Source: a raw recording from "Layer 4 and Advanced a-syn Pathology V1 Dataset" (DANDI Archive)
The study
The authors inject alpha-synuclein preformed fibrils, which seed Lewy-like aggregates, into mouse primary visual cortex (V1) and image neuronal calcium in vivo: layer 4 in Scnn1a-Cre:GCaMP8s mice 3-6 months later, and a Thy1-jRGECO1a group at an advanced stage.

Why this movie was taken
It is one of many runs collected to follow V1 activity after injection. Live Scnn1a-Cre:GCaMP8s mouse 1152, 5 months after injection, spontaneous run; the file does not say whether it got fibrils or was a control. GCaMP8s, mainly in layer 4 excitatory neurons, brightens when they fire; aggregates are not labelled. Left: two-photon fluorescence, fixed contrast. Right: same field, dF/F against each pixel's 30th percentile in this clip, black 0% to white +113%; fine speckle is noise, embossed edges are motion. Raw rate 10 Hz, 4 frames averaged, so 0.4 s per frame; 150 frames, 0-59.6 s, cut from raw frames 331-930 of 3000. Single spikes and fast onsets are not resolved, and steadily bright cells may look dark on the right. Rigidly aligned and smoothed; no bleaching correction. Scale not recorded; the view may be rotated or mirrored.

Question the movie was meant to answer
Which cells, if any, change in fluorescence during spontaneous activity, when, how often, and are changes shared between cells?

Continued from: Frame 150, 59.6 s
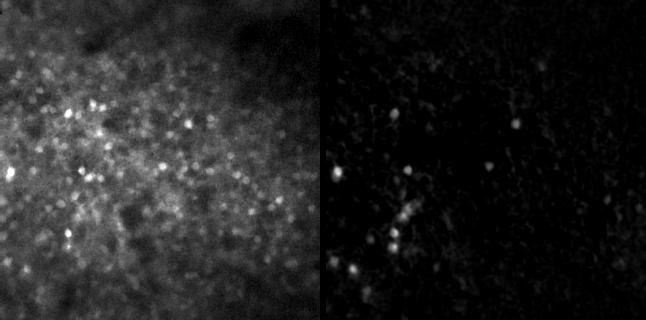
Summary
Layer 4 excitatory neurons amplify thalamic input through local recurrent synapses. When they spike, calcium enters and brightens GCaMP8s. Here, firing is sparse and rotates among small sets of cells, while most labelled neurons stay near baseline. Scattered cells are active at 0 s. A persistent cell and a neuron at the dim margin dominate until about 12 s, then fade. From 22 to 34 s a staged group takes over, led by the same margin neuron and an inward cell that had been modestly active before; the persistent cell returns weakly near 30 s. At 35.6 s one mid-field neuron begins an intense bout that stays above the display limit for about 8 s, with its processes briefly visible, and decays over several more. At 42.4 s about a dozen neurons, mostly mid-field, and local neuropil brighten together, five of the ensemble step up again at 44.4 s, and one recruited cell stays saturated beyond 50 s. Activity moves to the field edges by 54-58 s, including the persistent cell's third bout, and ends with local recruitment at 58.4-59.6 s. Bouts lasting seconds probably reflect repeated spiking, since GCaMP8s halves in about 0.2 s after a spike in mouse brain (PMC10060165), with slow calcium clearance contributing. Diffuse signal also rises and falls, but mostly with a field-wide change in raw brightness.

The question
The movie answers this partly. It clearly shows that individual neurons change: the margin neuron (8.4 s), the staged group (26.0 s) and the mid-field neuron (37.6 s) stand out against dark surroundings. Timing is reliable to about 0.4 s. Frequency is only roughly answered: most active cells show one to three bouts in the minute, several lasting 5-10 s or more, and spikes cannot be counted. Sharing is occasional and local, best supported at 42.4 and 44.4 s and more weakly at 9.2-9.6, 25.2 and 59.6 s; neighbours often separate afterwards. Population-wide sharing is unresolved because the diffuse steps change raw light by a similar fraction in bright somata, labelled tissue and the dim margin. Treatment effects cannot be judged from this animal alone.

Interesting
1. The rotation reuses cells. The margin neuron fires at 2-14 and 23-36 s, the persistent cell at 0-15, near 30 and from 55 s, and the inward cell and several edge and vessel cells also return. The soma that saturates at 42.4 s overlaps the one that opened brightest, though it may be a touching neighbour. This could mean a small, highly excitable subset. Recurrence is fairly certain; the cause is not. Extract traces from all 3000 raw frames and compare reuse with shuffled data.

2. The mid-field neuron was already bright at baseline before its saturated bout, and an adjoining branched structure followed a different time course. High sensor load, hyperexcitability or two separate cells could explain this; confidence in any one is low. Image a volume at higher speed, and combine it with targeted patch recording.

3. Diffuse signal dropped at 4.8, 8.4 and 12.0 s, then less regularly, by about 10-15% of raw light almost uniformly. Two other runs, one from another mouse, show equally large and uniform steps. Arousal-linked neuropil activity, brain movement or illumination changes are possible; I lean toward a non-neural brightness change contributing. Record pupil, locomotion and respiration alongside a calcium-independent fluorophore.

